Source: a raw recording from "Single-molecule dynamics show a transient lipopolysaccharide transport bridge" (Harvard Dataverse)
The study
The authors film single dye-labelled subunits of the LPS transport machine (LptA, B, C, D or E), which carries LPS from the inner to the outer membrane, in bacteria (inferred to be live Escherichia coli). They follow how the subunits move and how long spots last, and test altered LptC levels or forms and LpxC inhibition.

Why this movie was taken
It is one of several recordings made to compare LptB with and without arabinose induction of extra wild-type LptC; this is an uninduced control. Grey: labelled LptB, the cytoplasmic ATPase of the inner-membrane complex (tag and dye unknown). TIRF lights only the side of each cell next to the coverslip; cell outlines are not shown. Single panel, 30.7 µm square, 0.080 µm per pixel; 150 frames about 0.1 s apart (0-15.2 s), the start of a 51 s recording. No stimulus during filming. Spot-rich crop, lightly smoothed, static background subtracted, fixed contrast, no bleach or drift correction. Spots may vanish by bleaching, blinking or leaving the lit zone; some may be dye on the glass. Brightness and spot counts are not comparable between movies.

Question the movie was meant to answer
How do individual LptB spots behave over time, in position and persistence, when extra LptC is not induced?

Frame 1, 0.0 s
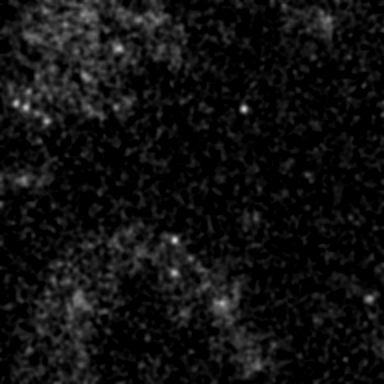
LptB is the ATPase of the machine that carries LPS out of the inner membrane. From other work, two LptB subunits sit on the cytoplasmic face beneath LptF and LptG, and their ATP binding and hydrolysis drive LPS extraction (PMC6744409). LptC, anchored in the same membrane, receives the LPS and passes it to LptA, which spans the periplasm to LptD-LptE in the outer membrane. An LptB complex joined to such a bridge should barely move, because a transenvelope link slows another inner-membrane protein, TolA, to outer-membrane mobility (PMC5852019), whereas an unbridged one should drift. Confinement alone is weaker evidence: inner-membrane TonB stays within about 0.3 µm even without ligand (PMC5147803). LptC docks LptA (PMC7237710), so its supply could shift that balance; here cells are expected to have roughly their normal LptC, apart from any leak from the plasmid.

At the start, about ten labelled LptB spots stand out as compact, diffraction-sized points, including a short row of neighbours, probably single complexes near the lit face of cells. Several lie in broad, grainy haze that may mark groups of cells, with LptB moving too fast or too deep to resolve, or autofluorescence. One bright spot sits well away from any haze and could be dye on the glass. A single frame cannot separate tethered from mobile LptB.

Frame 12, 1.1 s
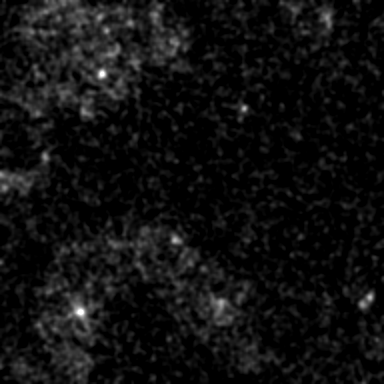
LptB is showing two behaviours: some complexes hold still while others stay in view only briefly. In the lower haze, two neighbouring spots keep their places within about a spot width. One lasts the whole 1.1 s, while the other is lost by 0.9 s without visibly moving away. Another LptB, about 6 µm farther along this haze, is also lit from the start and keeps its site. Free diffusion in the inner membrane would probably have carried them several tenths of a micrometre, so tethering through an LptC-LptA bridge fits. The isolated spot away from any haze is just as still, however, so adsorbed dye would look the same. Abrupt loss in place suggests bleaching or blinking rather than bridge release.

Elsewhere, LptB enters view and stays: one molecule becomes visible in the lower haze at about 0.3 s and brightens, and another lights up within one frame in the upper haze at 0.8 s, perhaps slowing, rising into the lit zone or recovering from a dark state. The short row keeps changing and fades by 1.1 s, so it may include mobile or blinking LptB.

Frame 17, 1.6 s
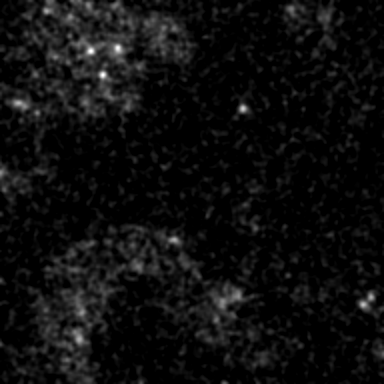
LptB mostly stays near one place while visible, and one of the newcomers is a return rather than an arrival. In the upper haze, the earlier molecule holds its place, now for about 0.8 s. Two more LptB spots emerge nearby at 1.4 s and stay within about a spot width through 1.6 s. One of them relights where LptB had been visible from the start until about 1.0 s, so recovery from a dark state is the simplest reading. The other has no earlier spot nearby and may have slowed on engaging an LptC-LptA bridge, entered the lit zone or left a dark state.

A bright LptB in the lower haze stays put while dimming, then is almost lost by 1.6 s. A spot appears roughly 2 µm away in that frame; the jump is too large for a membrane complex in 0.1 s, so it is probably another molecule. Bleaching or blinking explains the loss better than release.

At the upper haze's outer edge, neighbouring spots trade brightness at nearly fixed sites, suggesting blinking more than travel. The isolated spot again brightens in place, and a pair outside the haze also stays fixed, so adsorbed dye remains possible for both.

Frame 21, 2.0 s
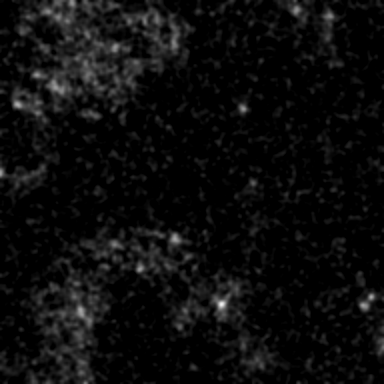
LptB occupancy in the upper haze turns over quickly here: the three resolved molecules fade one after another, with no sign of them acting together. The lowest disappears by 1.8 s. The second dims, recovers about 0.3 µm away, then is lost by 1.9 s. The third keeps its place until 1.9 s and is nearly gone by 2.0 s. The first two each shift about 0.3 µm beforehand. Fixed spots outside the haze scatter by less than 0.1 µm, so localisation noise alone is an unlikely cause; loosely held LptB or an overlapping neighbour fits better. Bleaching, blinking or release from an LptC-LptA bridge into faster motion all remain possible endings.

In the lower haze, two LptB spots about 6 µm apart, both lit since the start, stay at their sites while their brightness fluctuates; one is almost lost in the grain at times and sharpens at 1.7 s and again at 2.0 s, as a blinking tethered complex might. The isolated spot and the pair outside the haze remain fixed too, so adsorbed dye could behave the same way.

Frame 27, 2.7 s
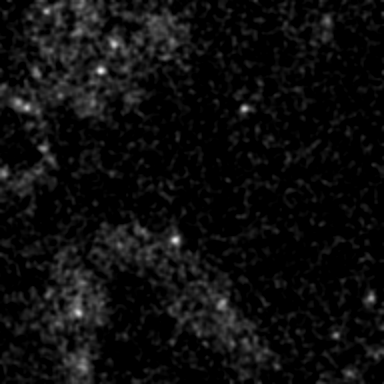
LptB in the upper haze shows slow creeping as well as blinking. The third molecule of the earlier trio, nearly dark at 2.0 s, relights at 2.1 s and stays visible through 2.7 s, by when it has crept about 0.3 µm in one direction since 1.4 s. Fixed spots wander by less than 0.1 µm, so this LptB is probably held only loosely or is drifting slowly in the inner membrane. Another appears abruptly about 2.4 µm away at 2.7 s, with no visible path.

The two lower-haze LptB spots seen since the start have now kept their sites for 2.7 s, moving no more than about 0.2 µm. One flickers and is bright again at 2.7 s, while the other dims in place from about 2.4 s. An LptC-LptA bridge anchored at both membranes could confine LptB this tightly, while dye photophysics probably causes the brightness changes.

Immobility alone does not prove a bridge. Outside the haze, the isolated spot is equally still, a new spot also stays fixed from 2.1 s, and one member of the pair is lost by 2.7 s, as adsorbed dye could do.

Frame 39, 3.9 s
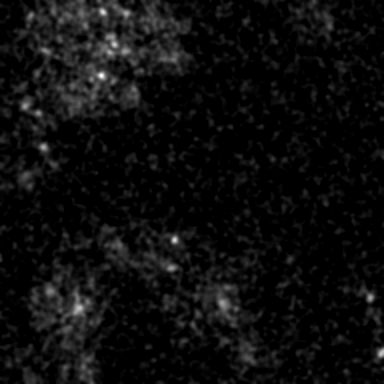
LptB stillness alone cannot identify a bridge: the two lower-haze spots lit since the start remain within about 0.2 µm after almost 4 s, but a spot outside the cells has been equally steady throughout. An LptC-LptA bridge and dye stuck to the glass both fit. A third lower-haze LptB vanishes at 3.3 s, returns faintly at its site at 3.4 s and is bright by 3.6 s, which favours blinking over release.

Other LptB is less rigid. In the upper haze, the molecule that appeared at 2.7 s stays put until 3.3 s, then sits about 0.4 µm away from 3.5 s onward. It may have made a short move between confined states, but a close neighbour lighting up would look the same. Nearby, two sites about 1.4 µm apart trade brightness; both are lit at 3.1 s, so they are two molecules. A streak spans them at 3.5 s. Such travel in one exposure is too fast for a membrane complex, so it may be unbound LptB or several aligned molecules.

The isolated spot loses most of its light in place by 3.5 s, consistent with dye on glass bleaching.

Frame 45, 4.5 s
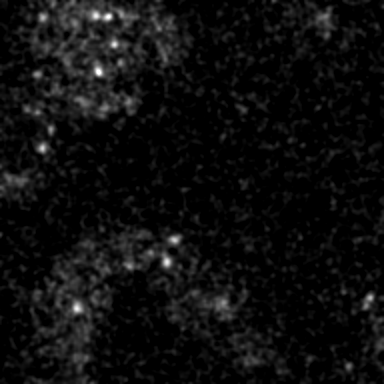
LptB now shows real mobility beside blinking. High in the upper haze, one bright molecule, first clear at 3.8 s, travels about 0.6-0.7 µm between 4.0 and 4.4 s through intermediate positions. Spots outside the cells scatter by less than 0.1 µm, so this is probably a complex diffusing in the inner membrane without a firm bridge.

Elsewhere in that haze, a molecule bright at 4.0-4.1 s fades at 4.2-4.4 s and is clear again at 4.5 s within about 0.1 µm, which favours dye blinking over release and recapture. Its neighbour about 2.6 µm away also dims at 4.2 s, returning by 4.3 s roughly 0.3 µm off, so it is less tightly held or was replaced.

In the lower haze, two LptB spots far apart stay fixed throughout, as LptC-LptA tethering predicts, although adsorbed dye does the same. Beside one of them, LptB signal shifts about 0.6 µm by 4.3 s and brightens. It is already partly double at 4.0 s, so two overlapping molecules in one cell contribute, though one may also be drifting.

One fixed spot outside the haze vanishes by 4.3 s, as bleaching or blinking of adsorbed dye might look.

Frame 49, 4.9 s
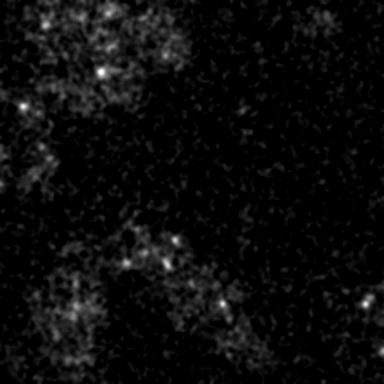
LptB keeps turning over one molecule at a time while the most confined complexes stay put. In the lower haze, one long-held LptB drops to about half its brightness at 4.6 s and merges into the grain by 4.8-4.9 s without moving, whereas the two neighbours several micrometres away remain. In-place loss fits bleaching or a dark state of a single dye, though fast departure from an LptC-LptA bridge cannot be excluded. The neighbour that had shifted about 0.6 µm now stays within about 0.3 µm and looks elongated at 4.8-4.9 s, as two overlapping molecules trading brightness would.

In the upper haze, the brightest LptB holds its site throughout. Of the close pair, one member is lost by 4.6 s. The other, the molecule that had been travelling, shifts by another 0.4 µm and is still visible, dimmer, at 4.9 s, so its motion is slowing but not clearly over. At the haze's outer edge, a dim LptB flares at 4.9 s near its existing site, just as another about 3.5 µm away fades, probably independent blinking rather than travel.

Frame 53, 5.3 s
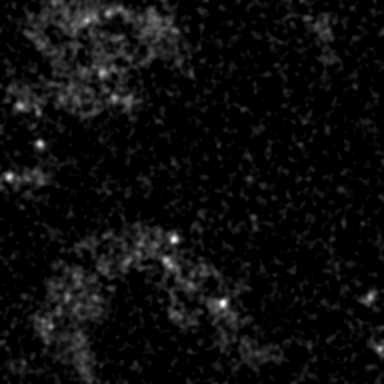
LptB holds its positions again, and the neighbour that seemed to drift 0.6 µm earlier now looks more like two molecules. Its spot is elongated at 4.9-5.0 s and partly resolves at 5.1 s into two points about 0.8 µm apart, lined up along one cell, so brightness trading between overlapping complexes explains most of the shift. The LptB beside it stays within about 0.2 µm.

High in the upper haze, the molecule that had travelled at about 4 s is now held within about 0.1 µm, as steady as dye on the glass. A mobile complex that stops is what docking onto an LptC-LptA bridge should look like, though another local trap would also stop it.

Several micrometres along the lower haze, a steady LptB nearly fades at 5.1 s, then returns to its site by 5.3 s, a dark state rather than bleaching. A third lower-haze molecule brightens at 5.0 s, then fades in place by 5.3 s.

The brightest upper-haze LptB remains fixed but dims at 5.3 s. In the small patch beyond the haze edge, one LptB brightens over 0.4 s, and another sharpens at 5.3 s; docking or dye recovery could do this.

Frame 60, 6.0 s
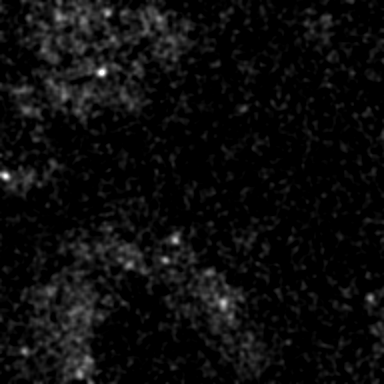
LptB again mixes held complexes with short-lived ones, and the brightest upper-haze molecule clearly recovers from its dip. It regains brightness from 5.4 s and stays within about 0.2 µm of its site through 6.0 s, so the dimming at 5.3 s was probably dye photophysics or a brief change of depth, not departure. Higher in the same haze, the molecule that had travelled and stopped also stays within about 0.1 µm, now for over 1 s. Two lower-haze neighbours and a third LptB several micrometres along keep their places despite fluctuating brightness. An LptC-LptA bridge would hold them so, but the remaining fixed spot outside the cells is as steady.

New LptB emerges in the lower haze without a traceable path: one molecule appears at 5.6-5.7 s and dims in place. Another flashes at 5.6 s and is clear again at 5.8 s where LptB had been visible until 5.1 s, so dye recovery is likelier than fresh docking.

In the patch just outside the upper haze, one LptB blurs slightly at 5.5 s and is gone by 5.6 s. A molecule at the haze's outer edge shifts by roughly 0.4 µm before fading, perhaps loosely confined; bleaching, release or poor localisation of a dim spot could explain its ending.

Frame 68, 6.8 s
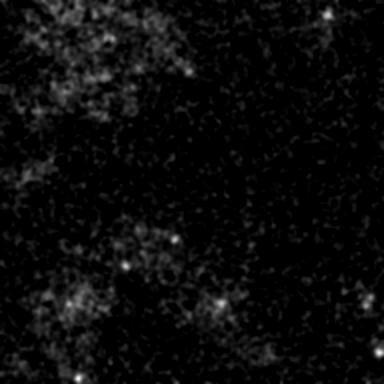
The longest-held LptB of the upper haze now drops out, while the most confined lower-haze complexes stay. Through 6.4 s that upper molecule remains bright and within about 0.1 µm of its site, then is lost within one frame at 6.5 s. It relights at nearly the same place at 6.6 s, more dimly, and fades into the grain over the next frames, so the first loss was probably a dark state. Release from an LptC-LptA bridge would probably have shown movement only if diffusion were slow. In the small patch below this haze, another LptB disappears in place by 6.3 s.

Two lower-haze LptB spots hold their sites throughout, as they have since the start. A third flickers between dim and bright at one position until it is lost at 6.8 s, and a fourth relights near its earlier site at 6.7 s, again favouring blinking at held complexes.

New LptB appears without a path: one at the upper haze's outer edge from 6.4 s stays fixed, and another lights up at 6.8 s in a faint patch far away. A spot far from the main haze resolves into two about 0.7 µm apart, probably neighbouring molecules or dyes.

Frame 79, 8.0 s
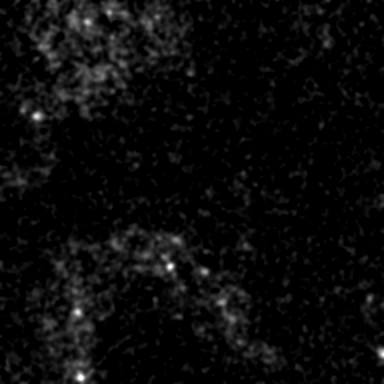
LptB shows a wide spread of dwell times within one population, and some of it wanders within its cell. In the lower haze, one molecule appears by 7.2 s about 2.4 µm from the fixed LptB nearest to it, where LptB had also been visible in the first second. Its signal shifts or splits at 7.5 s, is compact again at 7.7-7.8 s and by 8.0 s has slid roughly 0.4 µm along the cell. Fixed spots scatter far less, so loosely confined diffusion is likely, although an overlapping neighbour could contribute.

The two LptB spots lit since the start hold their sites; one dims in place at about 7.8 s, and the other blurs at 7.3 s and dims by 8.0 s. Tethering through an LptC-LptA bridge or adsorbed dye fits both, and the fading is probably dye photophysics. A third lower-haze molecule is lost by 7.2 s.

At the upper haze's outer edge, LptB drops out at 7.0 s and relights in place at 7.3 s. At its lower margin, a site faint at 7.5-7.8 s brightens sharply at 7.9-8.0 s, probably dye recovery or firmer docking. The LptB in the distant faint patch, lit at 6.8 s, is lost by 7.5 s.

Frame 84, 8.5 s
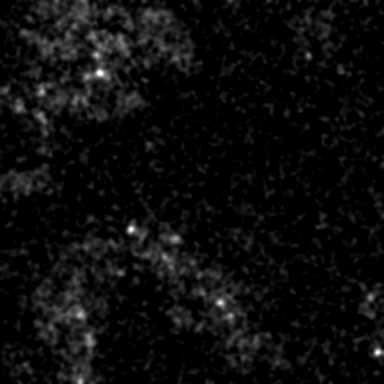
LptB turnover now centres on the upper haze, where a site that had been faintly lit since about 7.3 s brightens sharply at 8.1 s. It is also where the longest-held molecule dropped out at 6.5-6.9 s, so recovery of the same dye, or another LptB docking at a favoured place, fits better than a random arrival. The spot dims at 8.2 s, recovers and is bright at 8.5 s, within about 0.3 µm. A second LptB flashes about 2 µm away at 8.2 s, then persists more faintly near its site. Confinement over several frames fits complexes held by an LptC-LptA bridge, but docking and dye recovery would start the same way.

At this haze's lower margin, two LptB neighbours trade brightness and shift by no more than about 0.4 µm. Both fade by 8.4-8.5 s, so the site that sharpened at 8.0 s gave only a brief bright phase.

In the lower haze, a closely spaced group dims at 8.3 s, partly relights at 8.4 s and fades again, which favours blinking over release and recapture. Another LptB sharpens at its existing faint site, and a new one appears only at 8.5 s, too late to judge its dwell.

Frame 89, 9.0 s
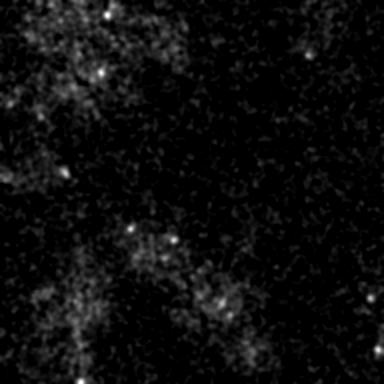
LptB stays confined at several sites, and the upper-haze molecule that brightened at 8.1 s now joins the longer-lived group. It stays within about 0.3 µm of its 8.5 s position despite fluctuating brightness, looser than a spot fixed to the glass but compatible with a complex held by a flexible LptC-LptA bridge. Its companion about 1.6 µm away flickers and is lost by 8.9 s, so neighbouring LptB molecules behave independently.

In the lower haze, one LptB holds throughout, and another about 3.5 µm away, which lit up at 8.5 s, stays within less than 0.1 µm. Farther along, one site dims from 8.6 to 8.8 s while another, about 1.8 µm away, is bright; the first then relights in place. A single LptB shuttling exactly between two sites is less likely than two held molecules blinking.

In the small patch below the upper haze, LptB appears by 8.8 s and brightens without moving through 9.0 s, as docking or dye recovery might look. Another appears in the upper haze only at 9.0 s.

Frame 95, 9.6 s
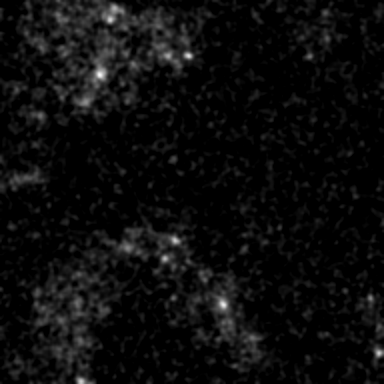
LptB's most confined complexes persist while others end abruptly, so dwell times still vary molecule by molecule. The upper-haze LptB first lit at 8.1 s remains within about 0.2 µm of its site. It looks weak and double at 9.5 s but is compact and bright again at 9.6 s, so noise, blinking or a close neighbour explains that frame better than departure. About 1.5 s at one place fits tethering by an LptC-LptA bridge.

In the small patch below, LptB stays fixed through 9.4 s, then is lost within one frame. A second LptB, about 3 µm away and clear only at 9.3-9.4 s, fades at the same time, probably by coincidence.

In the lower haze, one of two LptB molecules about 3.5 µm apart disappears by 9.2 s, while the other holds its site. Farther along, another brightens in place. At the upper haze's outer edge, LptB appears at 9.4 s without a path and stays put; docking and dye recovery remain indistinguishable.

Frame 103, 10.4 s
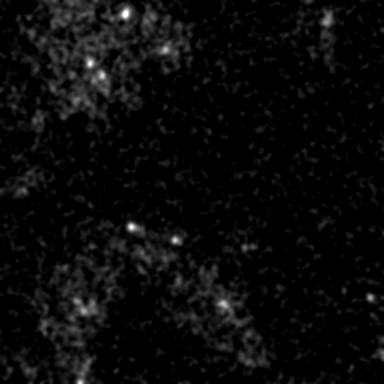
LptB in the upper haze is clearly moving at several places now, while other complexes stay confined. The molecule bright since 8.1 s remains within about 0.3 µm of its site, so a dwell of about 2.3 s still fits an LptC-LptA bridge. Beside it, another LptB becomes clear by 9.9 s, and their separation grows from about 0.8 to 1.5 µm by 10.1 s, then roughly holds; its spot stays compact as it moves, which argues against two overlapping molecules trading brightness. A third molecule, clear from 9.7 s, creeps roughly 0.5 µm by 10.4 s. Fixed spots scatter by less than 0.1 µm, so these are probably unbridged or loosely held complexes diffusing slowly in the inner membrane, although a bridge on a flexible anchor is not excluded.

In the lower haze, two LptB molecules hold their sites. Near one, a site about 1.5-1.8 µm away is lit simultaneously from 9.7 to 10.1 s; if this is the earlier alternating pair, two separate molecules are confirmed. Near the other, a companion is lost by 9.9 s, and a new LptB brightens at 10.3-10.4 s, about 3.6 µm away, without a path.

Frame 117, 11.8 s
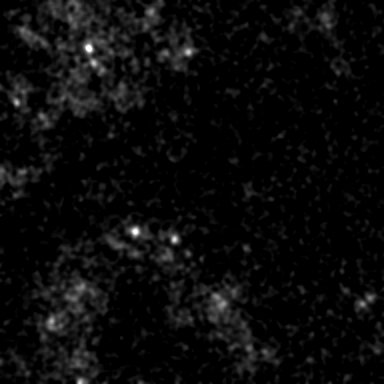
LptB is moving back and forth here rather than drifting one way, and one molecule appears to stop. In the lower haze, the LptB that lit up at 10.3 s is visibly mobile: while lit it travels about 0.5 µm by 11.0 s, dims around 11.1-11.3 s, and from about 11.6 s is steady at its new place. That is how docking of a diffusing complex onto an LptC-LptA bridge should look, although replacement during the dim phase is possible. The LptB near it stays within about 0.2 µm throughout.

In the upper haze, the pair whose separation had grown to about 1.5 µm is only about 1.0 µm apart at 10.6 s, so its earlier movement was a confined wander rather than steady drift. One member is lost by 10.7 s. The other drops out at 11.1 s, then relights at 11.3 s within about 0.2 µm and persists, as a dye dark state would look. A bright LptB appears about 1.3 µm away at 11.8 s. At the haze's outer edge, another moves about 0.5 µm along its cell from 10.8 to 11.8 s.

Farther along the lower haze, an LptB held since about 10.5 s is lost by 11.6 s, while another about 2.5 µm away, lit since about 11.4 s, remains; their overlap rules out one molecule hopping.

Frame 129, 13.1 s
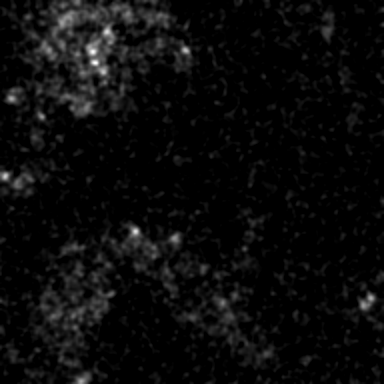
LptB in the upper haze now resolves into three neighbouring molecules that blink independently. They sit in a row about 1 µm apart, and brightness passes from one end member at 11.8 s to the other at 12.0-12.2 s, returns to the first at 12.6-12.9 s, and reaches the middle one by 13.1 s. Each stays within about 0.5 µm and all three are visible at 13.1 s, so this is not one LptB hopping along the row. Each wanders more than a fixed spot would, so they are confined rather than rigidly pinned.

In the lower haze, two LptB molecules about 3.3 µm apart keep their sites throughout. One of them was mobile at about 10.5-11 s and is now steady to within 0.1 µm, which fits capture by an LptC-LptA bridge. The other weakens at about 12.3 s and recovers in place, as a brief dye dark state would look.

At the haze's outer edge, LptB drops out at 12.5 s, returns by 12.7 s, and ends about 0.5 µm from its starting site, continuing its earlier movement along the cell. In the patch below, another LptB appears by 12.8 s and stays within a spot width; docking and dye recovery remain indistinguishable.

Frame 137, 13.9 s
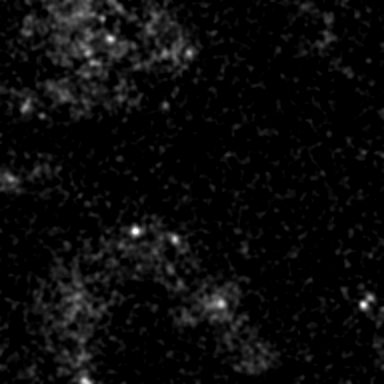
LptB in the upper haze makes the clearest change from moving to still so far. The row noted as three molecules is joined by a fourth, about 1.7 µm from its upper end. This molecule slides about 0.5 µm along its cell between 13.1 and 13.7 s, stays bright, and then stops, holding within less than 0.1 µm through 13.9 s. Docking of a diffusing inner-membrane complex onto an LptC-LptA bridge would look like this, though any other trap would too, and a close neighbour taking over is not fully excluded.

The rest of the row dims one molecule at a time. Its lowest member stays within about 0.2 µm until 13.6 s and is lost by 13.8 s. One middle member fades from 13.6 s; the other is bright until 13.8 s and then weakens at 13.9 s. In-place dimming fits bleaching or blinking, though release into fast diffusion is not excluded.

In the lower haze, two LptB molecules about 3.3 µm apart again hold their sites. Nearby, another appears at 13.2-13.3 s without a path, stays near its site and fades at 13.9 s; a fourth, elsewhere, lasts only from 13.4 to 13.6 s. Farther along, LptB brightens at its existing site, probably dye recovery.

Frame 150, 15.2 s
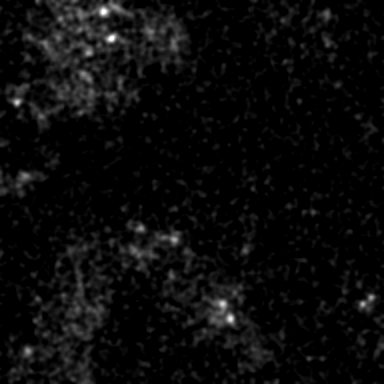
LptB ends this stretch with one newly stopped molecule still held and another coming loose. In the upper haze, the molecule that slid and stopped at 13.7 s stays within about 0.1 µm to the end, about 1.5 s, as steady as dye on the glass; this fits capture by an LptC-LptA bridge. Another LptB lights up about 2.4 µm away at 14.3 s, dims at 14.5 s and returns near its site by 14.6 s. A member of the old row brightens again, is bright at 15.0 s and fades by 15.2 s. The haze-edge molecule blinks at 14.3 s and is lost by 14.8 s.

In the lower haze, the LptB that had been steady since about 11.6 s starts to move at 14.1 s, shifts about 0.5 µm by 14.4 s and ends dim, perhaps released or replaced. Its partner holds. Farther along, an LptB is joined by another from 14.8 s, and both are visible about 1.4 µm apart at 15.2 s, confirming two molecules.

Over 15 s, LptB with uninduced LptC thus mixes strictly still spots with complexes that wander slowly within their cells, and a few seem to switch between the two. Dye blinking and bleaching prevent reading dwell times directly as bridge lifetimes.

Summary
From other work, LptB is the ATPase of the inner-membrane complex that extracts LPS and passes it through LptC and LptA to LptD-LptE in the outer membrane (PMC7237710). A complex joined to this bridge should be held in place, while an unbridged one should drift in the inner membrane.

About ten labelled LptB spots stood out at 0.0 s. Averaged over the recording, the haze resolves into packed rods about 0.7 µm wide and 2-3 µm long, so it marks cells filled with unresolved LptB or autofluorescence. Two lower-haze spots were lit in every frame and scattered by less than 0.1 µm, but so was a spot outside the cells. Many other LptB spots wandered 0.3-0.7 µm within their cells over 1-3 s. Three seemed to move and then stop: at about 4.8 s, between 11.0 and 11.6 s, and at 13.7 s. The second appeared to come loose at 14.1 s. Elsewhere, LptB mostly appeared and disappeared in place, blinking independently of its neighbours.

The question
Partly answered. LptB is not uniformly held. The strictly still spots show no growth of displacement with time, whereas many in-cell spots spread further over 0.1-1 s, as slow, mostly confined diffusion would (roughly 0.06-0.15 µm²/s in the clearest mobile phases). Still phases lasting 1-2 s fit tethering through an LptC-LptA bridge, and mobile ones fit unbridged or loosely held complexes. Confinement within a few tenths of a micrometre is weaker evidence, because inner-membrane TonB is confined on that scale without ligand (PMC5147803).

Persistence is not resolved. Many losses reverse at the same site (4.2-4.5 s, 11.1-11.3 s), as dye blinking would produce, so dwell times cannot be read as bridge lifetimes. Fast LptB would blur into the haze, so the mobile fraction is unknown. One other uninduced and one induced recording also mix still and wandering spots, so this movie alone cannot show an effect of LptC level.

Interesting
1. Three molecules changed from moving to still (3.8-4.8 s, then held to about 6.0 s; 10.4-11.2 s, then 11.6-14.0 s; 12.7-13.6 s, then held to 15.2 s). Docking onto a bridge would do this; another trap or a blinking neighbour could too. Confidence is moderate for the movement and stop, low for the cause. Sparser labelling, two-colour tracking with LptD and an LptC mutant that cannot bind LptA would test it.

2. Two lower-haze sites never went out for long in 15 s, unlike most in-cell LptB, and behaved like a fixed spot outside the cells. They may be adsorbed dye rather than very long-lived bridges. Confidence is moderate. Filming dye-treated untagged cells with marked outlines would separate these.

3. One upper-haze site was lit again and again (0.8-1.7, 2.7-6.6, 8.1-10.6 and 11.9-13.6 s, within about 0.3-0.4 µm). It could be one blinking complex or a place where bridges re-form. The recurrence is clear but the cause is uncertain. Stepwise bleaching analysis and mapping against labelled LptD would test it.

